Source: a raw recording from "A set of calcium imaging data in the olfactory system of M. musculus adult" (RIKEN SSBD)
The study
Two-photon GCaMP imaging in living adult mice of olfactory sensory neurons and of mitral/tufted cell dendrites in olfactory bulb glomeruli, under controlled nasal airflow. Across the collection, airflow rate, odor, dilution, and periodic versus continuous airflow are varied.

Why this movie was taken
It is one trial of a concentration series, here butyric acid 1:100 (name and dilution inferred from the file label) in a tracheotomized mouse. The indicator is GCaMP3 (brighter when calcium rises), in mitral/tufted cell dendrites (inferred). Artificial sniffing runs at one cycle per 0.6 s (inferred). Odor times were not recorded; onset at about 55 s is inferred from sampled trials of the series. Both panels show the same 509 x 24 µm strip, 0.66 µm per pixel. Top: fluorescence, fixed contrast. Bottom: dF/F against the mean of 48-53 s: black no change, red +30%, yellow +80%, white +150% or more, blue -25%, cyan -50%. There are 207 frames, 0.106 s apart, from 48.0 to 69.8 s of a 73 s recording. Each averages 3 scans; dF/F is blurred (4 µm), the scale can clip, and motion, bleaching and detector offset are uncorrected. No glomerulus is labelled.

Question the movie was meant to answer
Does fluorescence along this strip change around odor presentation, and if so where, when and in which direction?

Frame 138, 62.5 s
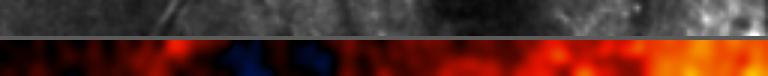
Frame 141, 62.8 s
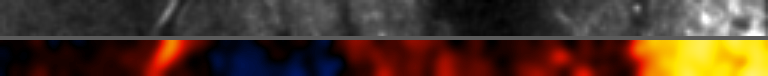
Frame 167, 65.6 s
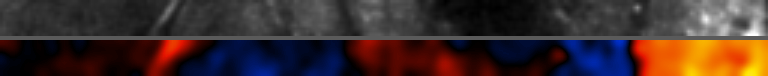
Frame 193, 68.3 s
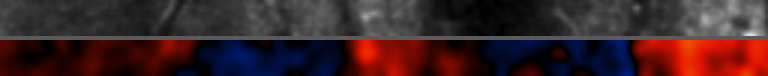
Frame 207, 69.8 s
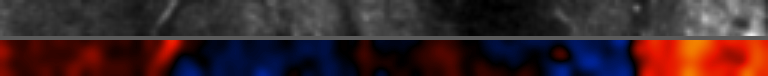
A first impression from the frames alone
The oblique process has its own time course: an early odor response, a plateau, then a second rise after odor withdrawal that its flanking neuropil lacks. Frames: the process brightens with the dim end from 55.5 s and stays above it as that tuft fades from about 57 s. It holds about 20-30% above baseline through steady odor, rises again to at least 35% at 62.8-63.6 s, when it is clearly brighter in the raw strip, then fades slowly to 69.8 s. The flanking neuropil is then near baseline on one side and slightly below it on the other, so light scattered from neighbours cannot easily explain the second rise. Its late course resembles that of the bright end, several hundred micrometres away. Inference: it could be a dendrite passing between glomeruli and serving another glomerulus or cell type, with an on-plus-off response. An axial shift bringing a bright process into focus is the main rival.

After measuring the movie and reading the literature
One thin nerve fibre brightens again after odor
In one trial with butyric acid, one thin nerve-cell process at the edge of an odor-processing cluster brightened when the odor started, partly faded, then brightened again within about a second of the odor's apparent end while most of the tissue beside it did not; two trials with another odor lacked this second rise, and the same odor could not be tested again.

What is missing comes first: this is one process, in one mouse, in one butyric acid trial, with no repeat, z-stack, odor clock or airflow-only control. Two Hex trials show the process respond to odor onset (2 of 2) but not rise again (0 of 2).

At the border of the dim-end tuft a thin oblique process, 2-3 native pixels wide, rises with that tuft at 55.7 s, falls to a plateau by about 59 s, and climbs again with a half-rise at 62.7 s, about 0.4 s after the tuft most active during odor has halved. On the movie's own dF/F scale the plateau is 30% and the second peak 48%. All four segments of its length show it. The first reader's description holds with one correction: a second parallel process 8 µm to the right also gains after odor, in three of three movies, so the near right flank is not silent.

Scatter is unlikely: flank traces predict under a third of the rise. Axial focus is the harder rival and I give it 15%. Against it, there is no in-plane step at odor end, simulated shifts dim the ridge, and fractional sniff modulation goes from 0.078 to 0.121 with a changed phase, which a pure brightness gain would not produce. For it, other thin structures brighten together, spatial patterns change more across odor end than within windows, the ridge sharpens, and y drift is larger than in Hex. Changed activity could explain those too. Frame averaging and display blur could not create the rise, since the gray strip shows it.

The reader's resemblance to the bright end is real, but a shared unit is unlikely: in Hex the process responds strongly while the bright end barely changes, and in Bua their sniff phases differ. The phase change itself is not special; the process also changes phase after Hex without a second rise.

Best explanation, inferred at 45%: an M/T neurite in or beside the dim-end glomerulus with a cell-specific post-odor response. A passing or juxtaglomerular cell fits nearly as well. The mechanism, rebound or lingering butyric acid, is untested. OFF responses are known in juxtaglomerular neurons (PMC3578271), M/T cells signal concentration decrements (PMC6397952), and sister cells diverge (PMC5890244). What remains new is modest: both an on and a post-odor rise in one border process. The source paper could not be opened.

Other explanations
1. Axial shift adding to or producing the second rise: about 15%. For: three other thin structures gain at that time; pattern correlations fall across odor end; y drift is larger than in Hex. Against: no in-plane step at odor end (0.09, 0.12 px before; 0.06, 0.14 after), the fractional sniff modulation and phase change, and the signal falls while drift goes on growing. Not excluded without z data.

2. Scatter or blur from neuropil: about 3%. Against: narrow ridge, flat flanks, flank fit fails.

3. Dendrite of the bright-end glomerulus (about 330 µm away): about 10%. For: dim+bright mixture fits Bua with R2 0.87, and Bua weights still give R2 0.90 in Hex 1:2700. Against: R2 0.75 in Hex 1:300; the bright end changes only +0.04 to +0.33 in Hex while the process rises +0.8 to +1.5; sniff phase differs by +63 (39 to 84) degrees during odor and -43 (-63 to -26) after; its second rise is about 0.4 s earlier.

4. Passing dendrite or juxtaglomerular/external tufted cell serving a glomerulus outside the strip: about 27%. Fits the measurements nearly as well as the best explanation.

Mechanism, untested and separate from the above: release from inhibition, or re-excitation as residual butyric acid thins. For the latter, the bright end also rises at 62.3 s and stays high for over 7 s.

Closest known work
Nearest: PMC3578271 (passages read), OFF calcium responses in mouse juxtaglomerular neurons that follow odor offset when duration is changed. Same: post-odor calcium rise in single elements near glomeruli, in vivo two-photon. Differs: cell bodies, synthetic dye; its Figure 4 example has separate ON and OFF cells. Left as new here: one glomerular-border process with both an on and a post-odor rise, in one trial.
PMC6397952 (passages read): a subset of M/T cells signals concentration decrements. Differs: spikes, awake mice, concentration steps.
PMC5890244 (passages read): sister M/T cells of one glomerulus respond diversely. Differs: spikes, first sniff only.
PMC8059884 (passages read): varied glutamate time courses on M/T dendrites, including slow return after offset. Differs: input signal, no second rise in the passages read.
PMC3610170 (passages read): apparent offset responses in awake mice can come from sniff bursts; here sniffing is artificial.
PMC4672005 and PMC4219419 (searched inside): no offset response in the passages returned.

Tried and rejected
- Sniff-phase change as a novelty: dropped. In Bua the process phase goes from 172 to 76 degrees after odor, but in Hex 1:2700 it also moves, -56 to -125, and in Hex 1:300 -2 to -36, both without a second rise. So it is not specific to the second rise; the right flank and dim tuft also share the Bua plateau phase.
- Sniff-locked amplitude as proof against focus: weakened. The second parallel process is barely sniff-locked after odor (0.021), so its own gain is not shown to be calcium; the spot at x=212 is sniff-locked (0.091).
- Ridge centroid and width: centroid -0.49 to -0.12 px, rms width 1.42 to 1.00 across odor end. The ridge sharpens, which fits either a brighter process over a darker tuft or better focus.
- Flank-only and mixture fits. Duplicate frames: none; clipping 0.05%.
- 2-5 sniff cycles limit each phase estimate to coarse ranges. The printout of a check was cut before the last Hex 1:300 pattern values.
- Averaging: each frame is a mean of 3 scans and the dF/F panel is blurred by 4 µm. Neither can produce a late rise seen in the gray strip. The excerpt cannot show the first 48 s, so earlier spontaneous rises are unknown.

